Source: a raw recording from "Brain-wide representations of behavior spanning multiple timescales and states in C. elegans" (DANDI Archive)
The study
The authors record calcium across the head neurons of freely crawling adult C. elegans while measuring locomotion and feeding with a separate camera, to ask how neurons represent behaviour, over which timescales, and how this depends on the animal's state.

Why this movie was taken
It is one recording of many, not chosen for what it shows, and may be uneventful. Young adult, NeuroPAL strain SWF702, spontaneous behaviour, no stimulus. Spots are neuronal nuclei. Left: GCaMP (brighter when calcium rises) as recorded, turning with the head. Top right: the same, centred and rotated to hold the head roughly still. Bottom right: calcium-insensitive red markers, aligned alike; changes shared with this panel are motion or focus. 100 volumes (177-276 of 1600), one per 0.6 s, 0 to 59.55 s; 0.36 µm per pixel. Reversals over 1 s, annotated from behaviour: 0.0-4.8, 15.0-21.1, 25.3-27.7, 31.9-40.9 and 51.1-52.9 s. Limits: maximum projection over depth, so nuclei overlap; fast movement smears them; alignment is rigid, so bending remains; bleaching is uncorrected; contrast is fixed; neurons are not identified; the picture may be rotated or mirrored.

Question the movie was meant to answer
Do any nuclei change in GCaMP brightness independently of the red channel, and if so, where, when, and with what relation, if any, to crawling direction?

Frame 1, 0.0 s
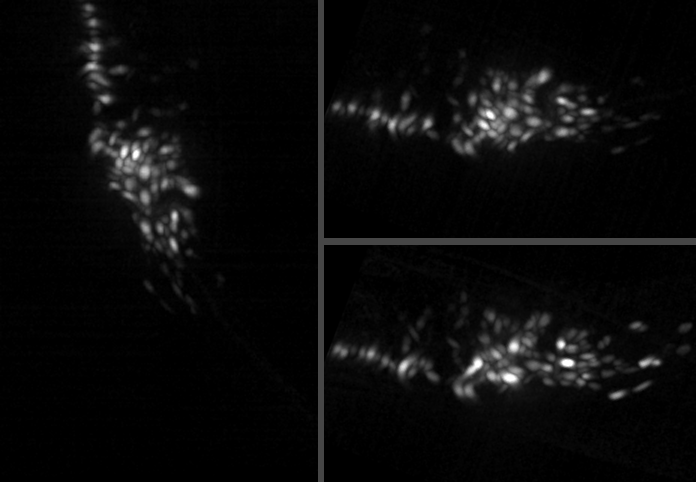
The head nervous system of an adult *C. elegans* is working here while the animal backs up, since the annotated reversal runs from 0 to 4.8 s. Neuronal nuclei pack into ganglia around the pharynx. The darker gap between the large posterior cluster and the smaller anterior one is probably the nerve ring, where the neurites synapse but few nuclei lie. Sparse nuclei, stretched by motion in this volume, reach toward the nose, and a single file behind the ganglia probably marks the retrovesicular ganglion and the start of the ventral cord, though some of its evenly spaced spots may be repeated images.

When a neuron depolarises, calcium enters through voltage-gated channels and reaches the nucleus, where GCaMP brightens over about a second. In other recordings, AVA, AVE, RIM and AIB drive reversals, while AVB, RIB and RID drive forward crawling (PMC11326294). The experiment asks whether such states appear here as the worm alternates direction.

At this moment a closely spaced pair at the dorsal rear of the posterior cluster and several anterior nuclei have the strongest GCaMP, while some nose nuclei are bright in the red markers but dim in GCaMP. This mismatch may reflect calcium, or simply unequal expression of the two reporters. One volume cannot separate them; changes across the coming switches to forward crawling can.

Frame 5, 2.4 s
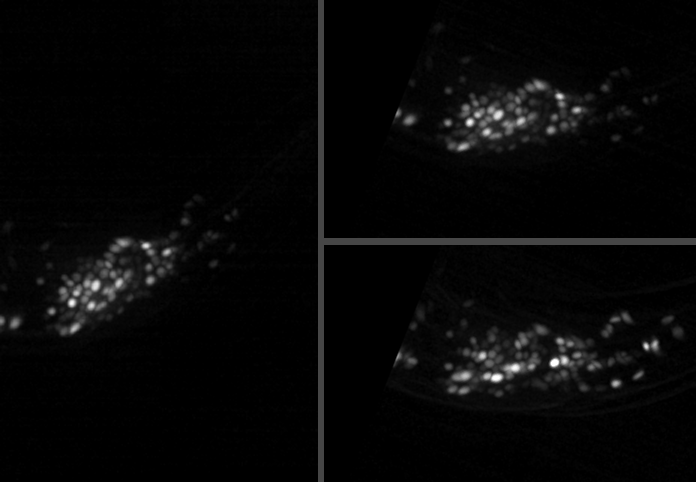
The worm is still in its first annotated reversal. Its head axis sweeps dorsally through roughly 100°, most of it within the first 1.2 s, then turns more slowly. In a reversal the head is drawn back along the body's curve, and head motor neurons such as SMD and RMD probably add bending by contracting neck muscle on one side; the recording cannot separate these two.

The close pair at the dorsal rear of the posterior cluster comes apart. One member keeps most of its GCaMP, while its more dorsal neighbour loses about 40% by 2.4 s, although the red markers there do not fall. Smear and overlap make this tentative, but it is the first plausible change that red lacks, and falling calcium during backing is what a forward-linked neuron such as AVB or RIB would show. The nose nuclei remain dim in GCaMP but bright in red throughout, which favours unequal expression or steadily low calcium over a brief calcium dip.

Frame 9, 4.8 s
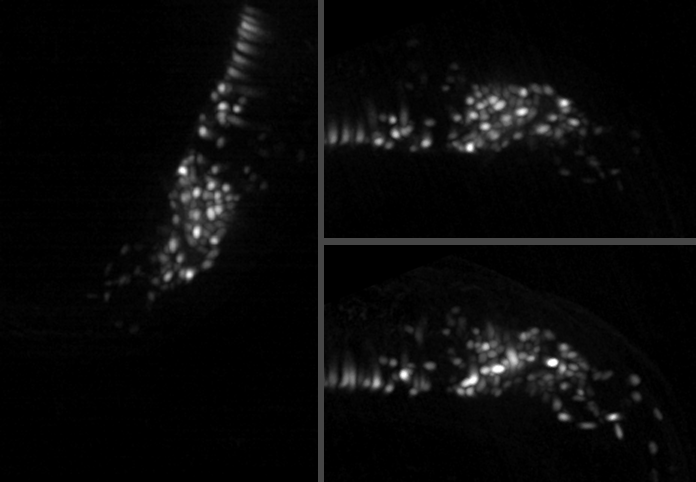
The worm is finishing its reversal with a deep head reorientation. The head swings back ventrally by roughly 110–120° between 2.4 and 3.6 s, then turns more slowly, and by 4.8 s the nose is curling strongly. At 2.4 s it tilted away from the side carrying the posterior file of nuclei; now it bends toward that side. If the file is ventral cord, this is a dorsal-to-ventral switch, probably the start of a post-reversal turn. In other recordings RIV and SMDV are active in such turns, more in ventral than dorsal ones (PMC11326294); no such neuron is identified here.

One nucleus at the posterior ventral edge of the ganglia more than doubles in GCaMP between 1.8 and 3.6 s and stays bright to 4.8 s, while red there rises only by about a quarter to a third. Overlap or motion cannot easily explain so large a mismatch, so its calcium is probably rising late in the reversal. The dorsal-rear nucleus that was fading is now only moderate. The evenly spaced streaks farther back probably include repeated images of moving nuclei, so they cannot be counted as neurons.

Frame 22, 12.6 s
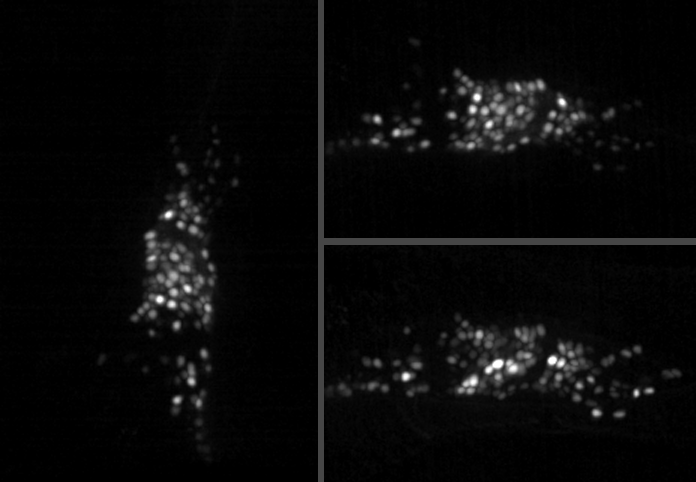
The worm has left its reversal and alternates its head bends, as in forward crawling. The head swings about 80° ventrally by 7.2 s, roughly 85° back dorsally by 9.0 s, then about 165° ventrally by 12.6 s, where it straightens. Ventral and dorsal neck motor neurons are probably exciting their muscles in turn, with body momentum and steering adding to the larger sweep.

Three nuclei change in GCaMP without matching red. The posterior ventral edge nucleus peaks at about 5.4 s, in the ventral turn, then declines slowly to roughly half by 12.6 s. A nucleus at the ventral rear edge of the anterior cluster, the anterior candidate, doubles by 6.0 s as the turn deepens and is back to its earlier level by about 10 s, although later ventral bending is just as large; this favours a link to the post-reversal turn over head angle. The posterior dorsal nucleus that faded in the reversal recovers by 7.8–8.4 s and stays bright through 12.6 s. Because it persists through opposite bends, it may follow forward crawling, like AVB or RIB in other recordings, but its identity is unknown and the next reversal must test this.

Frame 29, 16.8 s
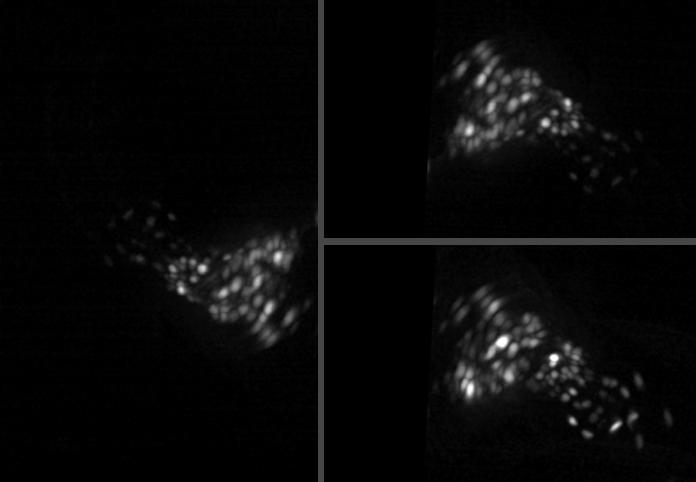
The worm switches from forward crawling to its second reversal, annotated from 15.0 s. The head swings about 45° dorsally by 14.4 s and is most of the way back by 15.6 s. The body then retracts: at 16.2 s the posterior file sweeps ventrally while most of the ganglia stay sharp, and by 16.8 s the whole head has pivoted dorsally by roughly 90° with the nose curled ventrally. Because the rear moves first, the pivot is probably mostly the head being dragged along the body's curve.

The anterior candidate, at the ventral rear edge of the anterior cluster, climbs again, nearly doubling in GCaMP between 13.2 and 16.8 s while red there stays dim and steady. A reversal link is possible, but the rise is under way by 14.4 s, before backing starts, and this nucleus was brighter still in the previous forward turn.

The posterior dorsal nucleus, strong until 15.0 s, falls by 15.6–16.2 s and is no longer prominent at 16.8 s. That fits forward-linked activity, but smear and overlap leave this tentative. Brightness at the posterior ventral edge at 16.8 s is shared with red, so it is not evidence of calcium.

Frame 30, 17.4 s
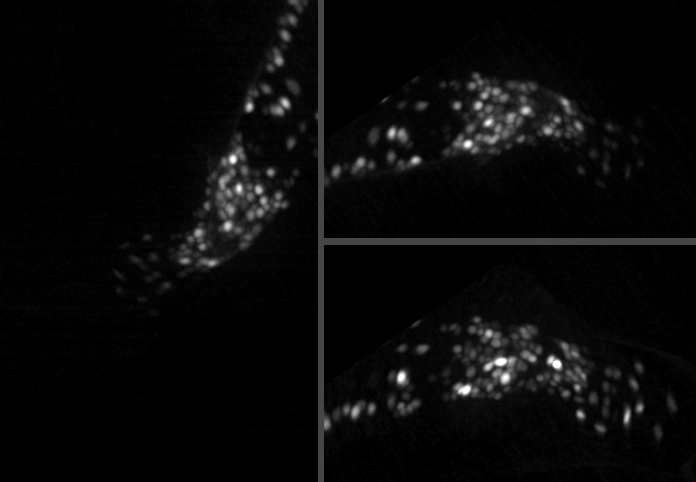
The worm, still reversing, realigns its head with the body: the head axis turns dorsally by roughly 50–60° in 0.6 s and the file behind the ganglia comes to lie almost in line with it. This probably reflects the head being pulled along the body's retreating path. The nose still bends ventrally, and its nuclei are stretched while the ganglia are nearly round, so the nose tip is probably still swinging.

Many of the posterior nuclei are now separate and round, on or just above the ventral edge, which strengthens the retrovesicular ganglion and ventral cord reading.

The anterior candidate is no longer among the brightest in GCaMP, although the reversal continues. Other anterior nuclei weaken too, so tilt or focus may contribute; sustained reversal activity is not supported. The posterior dorsal nucleus stays unremarkable, consistent with forward-linked activity. The posterior ventral edge is bright in GCaMP, but a strongly red nucleus overlaps it, so this volume alone cannot show rising calcium there.

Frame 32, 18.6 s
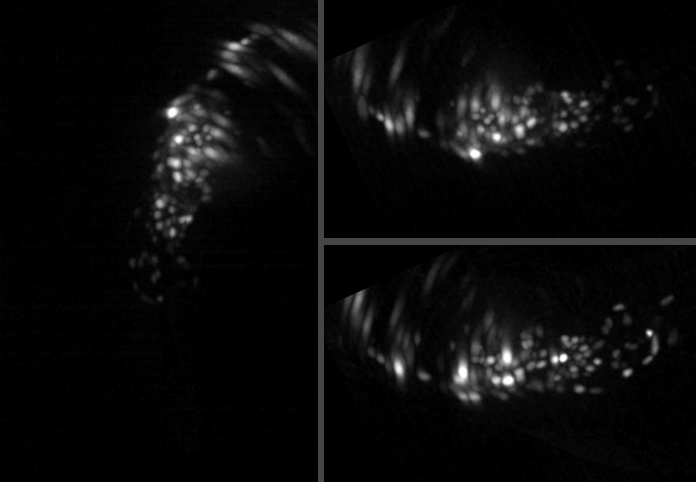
The worm is still reversing, and its bend now switches from ventral to dorsal. At 18.0 s the head is nearly straight and in line with the body. By 18.6 s the retrovesicular and ventral cord nuclei are sweeping dorsally, streaked by speed, while nuclei toward the nose stay round. The rear again moves before the front, as at 16.2 s but in the opposite direction, which fits a reversal wave travelling toward the head. In other work, A-class cord motor neurons drive backward locomotion with their own oscillations (PMC5780044); they are not identified here. The ventral nose bend has also relaxed.

The nucleus at the posterior ventral edge becomes the strongest in GCaMP. At 18.0 s it lies clear of the strongly red nucleus just dorsal to it and is already about twice as bright as at 16.2 s, with red there raised by only about a third; it rises further by 18.6 s. This makes rising calcium the best reading, as late in the first reversal. A close pair in the middle of the posterior cluster, near the nerve ring, and the nucleus just behind it are also beginning to stand out. The anterior candidate does not recover clearly.

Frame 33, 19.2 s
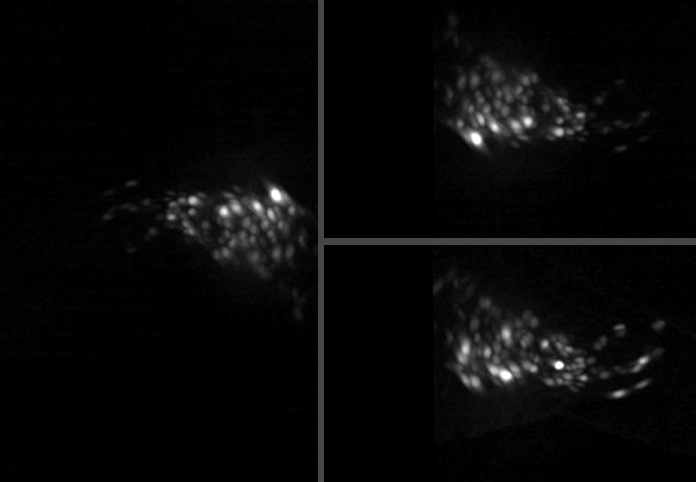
The worm is still reversing, and the head now follows the dorsal bend that reached the cord nuclei first. The head axis pivots ventrally by roughly 75° in 0.6 s, while the rear of the ganglia slants dorsally toward the body. This repeats the realignment at 17.4 s and is probably the head being dragged into line by the retreating body. The nose nuclei are stretched and also trail dorsally, so the head is concave dorsally; neck motor neurons may add to that. The cord nuclei have left the camera's field.

The nucleus at the posterior ventral edge remains the strongest in GCaMP, while red there stays moderate. Persisting through such a large pivot strengthens the case for raised calcium. A nucleus at this edge also brightened late in the first reversal and faded after it; if it is the same cell, it may follow late reversal or the coming turn rather than reversal onset. The anterior reversal candidate is at most moderately bright, so its link to reversal stays weak.

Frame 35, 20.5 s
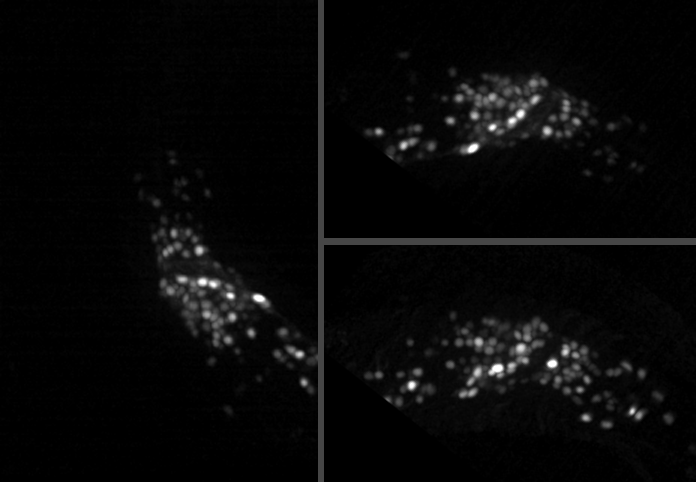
The worm is finishing its second reversal, annotated to end at 21.1 s, and its head bend switches from dorsal to ventral. By 19.8 s the head is nearly straight and its nuclei are streaked along the head axis, as expected if the retreating body pulls it backward lengthwise. By 20.5 s the head has pivoted roughly 50–65° ventrally in all, and the nose curls ventrally past straight. Round nuclei show that it has slowed. Passive realignment could straighten the head, but the extra curl probably needs ventral neck muscle, perhaps preparing a turn as near 4.8 s.

The nucleus at the posterior ventral edge remains the strongest in GCaMP, with only moderate red, in a sharp volume and after the bend has flipped. It was already bright during the dorsal bend at 18.6 s, so it does not simply report ventral bending; late reversal or turn preparation fits better. The close pair in the middle of the posterior cluster has brightened too, and with the nucleus behind it now forms a bright row; its front member is well above its level at 18.6 s with little added red, so it may have been recruited during this long reversal. The posterior dorsal nucleus stays low, and the anterior candidate is moderate.

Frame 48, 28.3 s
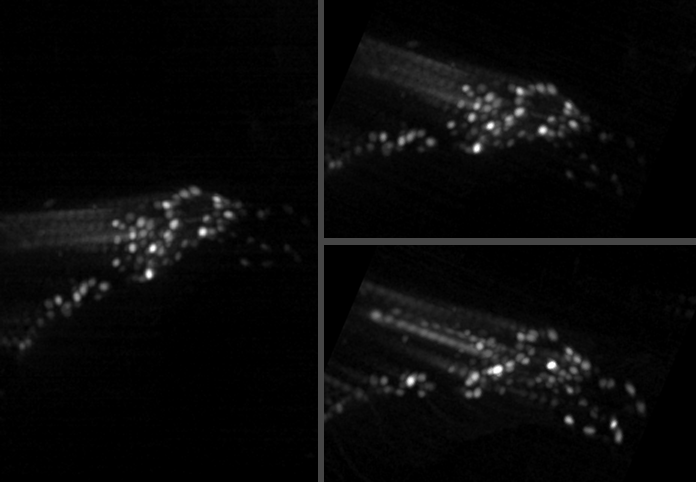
The worm makes a ventral turn, a short run forward, a third reversal (25.3–27.7 s), then resumes forward crawling. At 21.7 s the head and cord are both curled ventrally, so ventral contraction has spread past the neck. By 24.1–25.9 s a body segment, probably its own, lies along the ventral side of the head, as in an omega-like turn. The reversal starts near this close approach; touch could have triggered it, but contact is not resolved. By 28.3 s the nose again bends ventrally.

The anterior candidate is dim in the second reversal, doubles to a peak at 22.3–23.5 s in the ventral turn, drops to about half in the third reversal and is bright again at 28.3 s as the next turn begins, with far smaller red changes. As near 6 s, it follows the turns that come after reversals, not backing.

The posterior ventral edge nucleus stays among the strongest in GCaMP throughout, about a fifth lower after 24 s, so its calcium outlasts both reversals. The middle pair's front member stays bright to about 24 s, then dims. The posterior dorsal nucleus recovers only partly, by 24.1 s, and is low again during backing. Rapid motion smeared part of the 28.3 s volume, so missing ganglion nuclei there do not mean silence.

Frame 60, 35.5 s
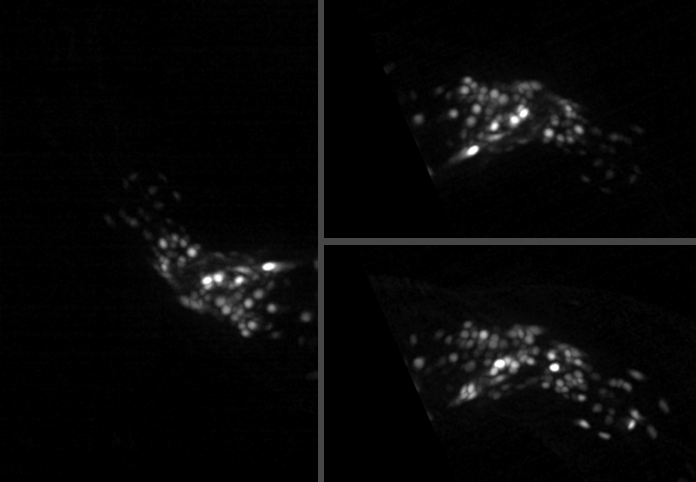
The worm curls its head ventrally through another 90–95° by 30.7 s while crawling forward, then backs out in its fourth reversal (from 31.9 s). The head pivots about 110° dorsally by 33.1 s and nearly as far again by 35.5 s, yet stays concave ventrally. This fits being dragged back along a ventrally curved path better than active dorsal bending. A body segment, probably its own, lies dorsal to and ahead of the nose for about 3 s before the reversal; touch is again a possible trigger, but contact is unresolved.

The close pair in the middle of the posterior cluster, unremarkable at 31.9 s, brightens in GCaMP by 34.3 s and is among the strongest at 35.5 s, with only moderate red. It also brightened late in the second reversal but not in the short third one, making it a plausible candidate for long reversals.

The posterior dorsal nucleus regains brightness by 30.1 s, in forward crawling, and is back to about half during backing, which supports its forward link. The anterior candidate peaks at 30.1 s in the ventral turn and is still bright at 32.5 s, then falls steadily to moderate. The posterior ventral edge nucleus is bright throughout the forward run and dominates again at 35.5 s.

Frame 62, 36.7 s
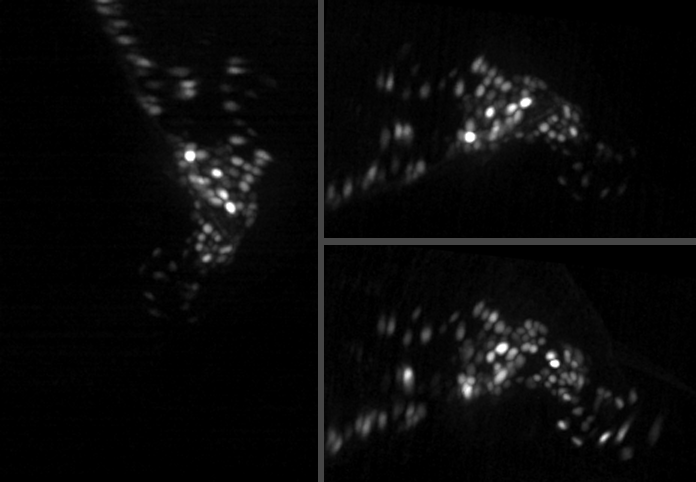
The worm is still in its fourth reversal, and its head keeps being drawn back around a ventrally curved path. The head pivots dorsally by another 110–120°, about 45° by 36.1 s and faster after that, while the nose and the ventral cord nuclei both stay angled ventrally. A head that rotates dorsally without bending dorsally fits backing along a ventral curve better than dorsal neck contraction. The cord nuclei are heavily streaked at 36.1 s while many ganglion nuclei stay compact, so the rear again moves fastest.

The close pair in the middle of the posterior cluster stays among the strongest in GCaMP, with only moderate red, as does the nucleus just behind it. Persisting through this pivot makes head angle a weak explanation and supports sustained calcium during reversal, as reported for AVA or AVE elsewhere; forward crawling after 40.9 s will test this. The posterior ventral edge nucleus also stays bright, but strong red beside it makes this volume less decisive. The anterior candidate does not rise.

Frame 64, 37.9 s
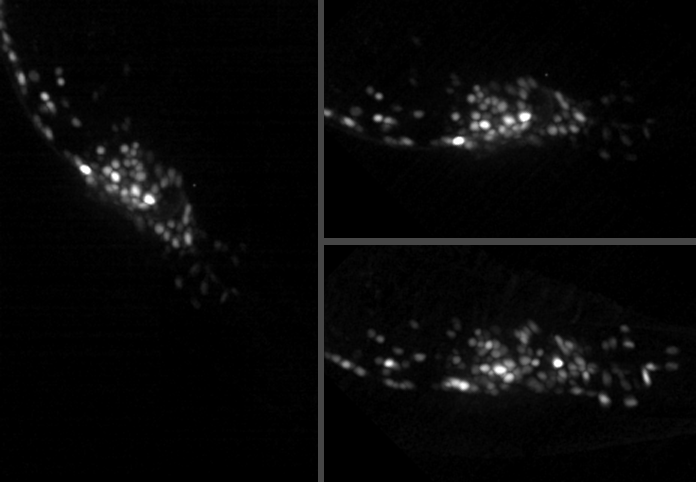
The worm is still in its fourth reversal, and the ventral curve its head was following gives way to a dorsal one arriving from the rear. By 37.3 s the ventral cord nuclei have swung from angling ventrally to curving dorsally, and the ganglia come nearly into line with them. The nose still droops ventrally at 37.3 s and is almost straight by 37.9 s. This rear-before-front order matches 18.6 s and fits another reversal wave travelling headward. Most nuclei are round again, so the head has slowed.

The front member of the close pair and the nucleus just behind the pair stay bright in GCaMP with only moderate red, although the head has unbent. That makes head curvature, like head angle, a weak explanation, and supports sustained reversal-linked calcium. The pair's rear member looks weaker by 37.9 s, possibly through overlap. The posterior ventral edge nucleus remains bright, but with strong red there, so this interval adds no evidence about it. The anterior candidate stays moderate.

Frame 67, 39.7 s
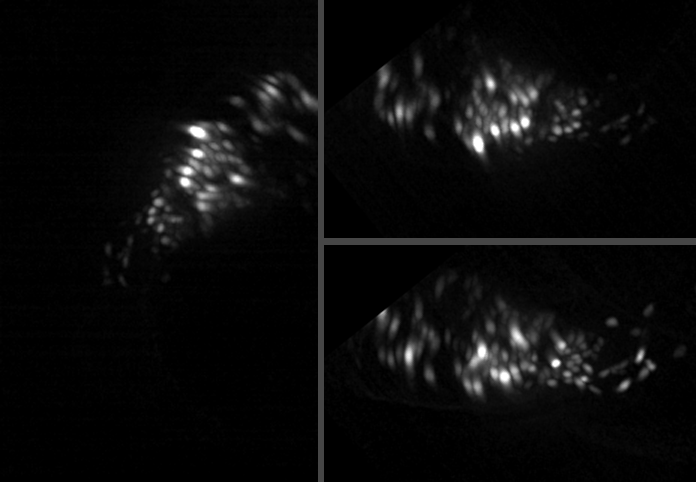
The worm is still in its fourth reversal, and the dorsal curve that reached its cord by 37.9 s is now drawn through the head. The cord nuclei sweep dorsally and streak by 39.1 s while ganglion nuclei are still round; by 39.7 s the ganglia streak too, and the head has pivoted roughly 80–90° ventrally, mostly in the last 0.6 s. This rear-before-front order repeats 18.6–19.2 s, so the pivot is probably dragging along the body's retreating path.

The posterior ventral edge nucleus stays strongest in GCaMP. At 39.1 s it separates from the strongest red nucleus, which lies just dorsal to it, so overlap with that neighbour no longer explains its brightness. The close pair and the nucleus behind it also remain bright; the pair's rear member recovers, making overlap likelier than falling calcium at 37.9 s.

A posterior dorsal nucleus, dim at 37.9–38.5 s, is about three times brighter at 39.1 s, with less added red. If it is the forward candidate, which had been low through this reversal until now, it is an exception to that link. So sudden a jump during the strongest dorsal bend could also be head roll bringing another nucleus into line.

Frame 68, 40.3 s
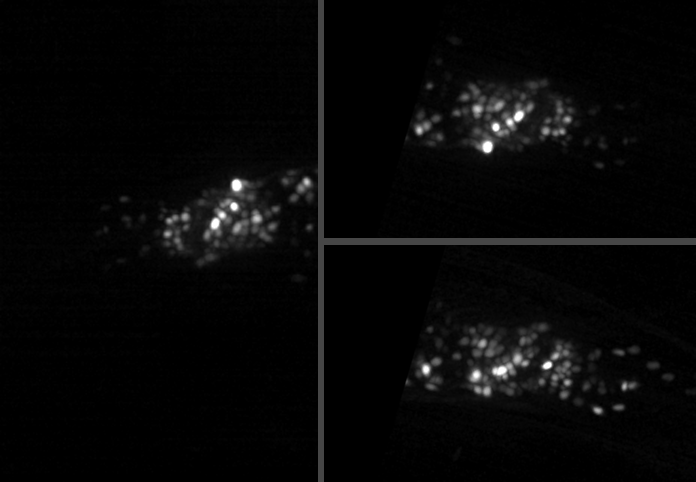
The worm is about 0.6 s from the end of its fourth reversal, and its head has come into line with the body. The head pivots ventrally by roughly another 40° and the dorsal curve disappears, leaving the ganglia and the visible cord nuclei almost straight. Round nuclei show that the head has slowed, which fits the last of the curve being pulled through the head. Unlike at 20.5 s, the nose has no strong ventral curl, so a turn is not yet evident.

The posterior ventral edge nucleus remains the strongest in GCaMP in this sharp volume, with only moderate red, so raised calcium is still the best reading. The close pair's front member also stays bright. Its rear member looks weaker again as the head straightens, as at 37.9 s, suggesting pose-dependent overlap. The nucleus behind the pair stays bright, but strong red beside it makes this volume less decisive.

The posterior dorsal nucleus falls to moderate within one volume, so its brightening at 39.1–39.7 s may partly have been roll or overlap.

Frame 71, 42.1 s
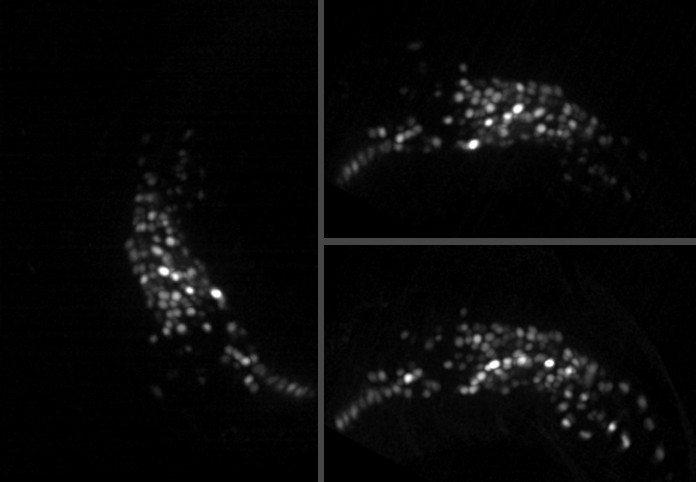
The worm ends its reversal and goes straight into a ventral turn. The nose bends ventrally by 40.9 s while the ganglia and visible cord are still nearly straight. The ganglia then bow, and by 42.1 s the cord is also curled ventrally. The head pivots about 75° in all, faster with each volume. This front-before-rear order is opposite to that at 37.3–39.7 s, so dragging by the body no longer explains the motion; ventral neck muscle is probably contracting actively, perhaps driven by RIV or ventral SMD neurons as in other recordings.

The posterior ventral edge nucleus remains the strongest in GCaMP through the switch, though perhaps less dominant by 42.1 s; its red stays moderate. This again argues against a purely reversal-linked signal. The close pair's front member also stays bright, and the nucleus behind it weakens only slightly. Barely a second after the reversal, slow GCaMP decay could hide falling calcium, so their reversal link is neither confirmed nor excluded.

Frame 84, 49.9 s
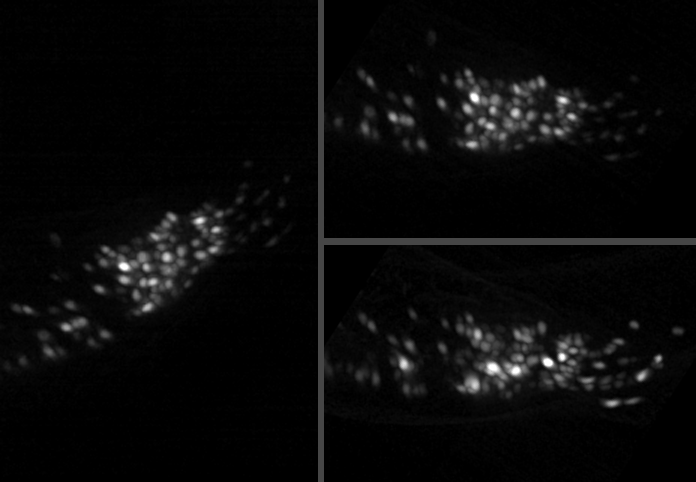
The worm crawls forward with large alternating head bends. Its ventral turn continues for another 50° to 43.3 s, then its head swings roughly 100° dorsally by 46.3 s, about 150° ventrally by 48.7–49.3 s, and has turned slightly back by 49.9 s. Ventral and dorsal neck motor neurons are probably driving these swings in alternation, with body steering added. A body segment passes ventral to the head at about 44–45 s without a reversal.

The anterior candidate doubles to a peak at 43.9 s, at the end of the turn, and is back down by 46 s with little red change; it does not rise in the later ventral bend. This is its fourth peak just after a reversal.

The close pair's front member stays bright in GCaMP until at least 47.5 s, over 6 s into forward crawling, before becoming moderate, while its rear member fades by about 47 s. Near the display ceiling the start of its decline could be hidden, but a strict reversal signal fits poorly. The posterior ventral edge nucleus also remains bright through both bends, then falls by a third by 49.9 s with red little changed, which favours falling calcium.

The posterior dorsal nucleus rises from about 44.5 s and is the strongest by 49.9 s, doubling with steady red, so its forward link gains support. A nucleus at the dorsal edge of the anterior cluster also brightens, less independently of red.

